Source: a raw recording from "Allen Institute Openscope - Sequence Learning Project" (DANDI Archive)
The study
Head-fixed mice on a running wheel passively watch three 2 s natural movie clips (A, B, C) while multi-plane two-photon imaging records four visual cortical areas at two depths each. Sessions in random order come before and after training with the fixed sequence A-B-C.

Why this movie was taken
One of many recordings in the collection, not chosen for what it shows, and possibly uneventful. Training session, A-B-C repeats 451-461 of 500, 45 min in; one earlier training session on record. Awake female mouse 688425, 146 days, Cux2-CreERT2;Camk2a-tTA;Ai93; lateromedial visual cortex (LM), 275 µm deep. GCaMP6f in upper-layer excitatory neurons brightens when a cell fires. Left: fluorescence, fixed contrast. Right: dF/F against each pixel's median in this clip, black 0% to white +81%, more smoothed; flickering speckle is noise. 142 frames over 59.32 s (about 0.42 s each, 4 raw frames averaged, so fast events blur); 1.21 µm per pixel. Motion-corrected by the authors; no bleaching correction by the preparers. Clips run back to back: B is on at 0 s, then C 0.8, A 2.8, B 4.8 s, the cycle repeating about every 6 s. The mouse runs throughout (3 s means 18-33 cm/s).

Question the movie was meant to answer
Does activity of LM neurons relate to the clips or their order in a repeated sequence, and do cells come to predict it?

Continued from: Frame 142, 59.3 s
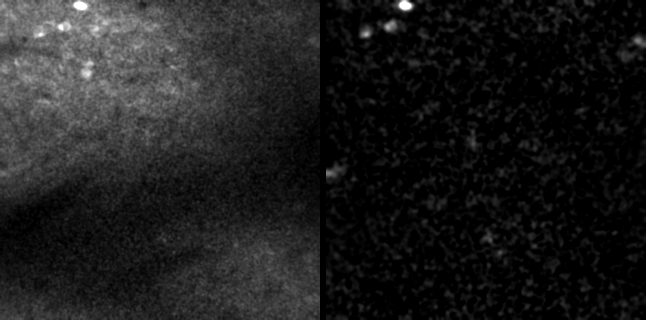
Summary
LM's upper-layer excitatory neurons pass brief activity between small sets of cells while most stay quiet. Spikes admit calcium, GCaMP6f brightens, and the signal fades over about a second; longer signals probably mean repeated firing. Visual input, feedback and running-related input could all recruit these cells.

One soma in the bright neuropil fired strongly at the B-to-C change at 6.7, 12.6, 18.5, 24.8, 30.7 and 54.7 s, and weakly near 37, 43 and 48.5 s. One or more of a local group near the neuropil's edge fired in A in five cycles running, at 15.6, 21.9, 27.8, 34 and 40 s; one member returned at 52.2 s, and none at 46 or 58 s. A ring-shaped soma fired late in C at 8.4, 32.4 and 56.4 s. A dim edge soma rose within 0.6 s of B's onset in nearly every cycle. The movie ended in B at 59.3 s with another small set active.

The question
Yes, for a relation of some neurons to the clips; not shown, for prediction. At least six cells fire at a fixed phase of the 6 s cycle far more consistently than when each cycle's phase is shuffled, though most skip cycles or vary in strength. The diffuse neuropil signal is phase-locked too, rising a few percent about 0.4-1.2 s into A and 1.2-1.6 s into B, in proportion to local indicator brightness. Running, averaged over 3 s, does not track overall activity. In V1 also, movie responses are sparse, precisely timed episodes that vary from trial to trial (PMC8397750).

Firing before a change (18.5, 32.4, 54.7 s) fits late-clip scenes as well as anticipation, because the order never varies here. In a random-order recording of the same field two days later, a soma at the late-C cell's position fired 1.3-1.7 s into six of eight complete Cs, whether C, B, A or grey came next, and was not seen firing elsewhere. That favours a late-C scene over anticipation of A for this cell. Whether any cell comes to predict the sequence needs many more random-order and pre-training trials.

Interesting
1. Neurons active in A are often close neighbours, yet peak and decay unequally (16.0, 28.6, 40.4, 52.6 s). They may share input or connections while spiking separately. Confidence is moderate, because scattered light or processes could mimic neighbours. Test with signal demixing, pairwise correlations against distance, and paired recordings or single-cell photostimulation.

2. Some strongly active somata show proximal dendrites that fade first (27.3-27.8, 52.2-52.6 s). Backpropagating spikes may load thin processes that clear calcium faster. Confidence is low to moderate, because small focus shifts can also reveal and hide processes. Test with fast volumetric imaging, a structural red label, or simultaneous somatic electrophysiology.

3. One soma stays bright, often with little dF/F (0, 16.0, 30.3 s). It could fire tonically, hold raised resting calcium, or simply contain more indicator. I am confident of its steady brightness but not of the cause, since a per-clip median hides constant activity. Test with calcium-lifetime imaging, targeted patch recording, and an activity-independent expression marker.

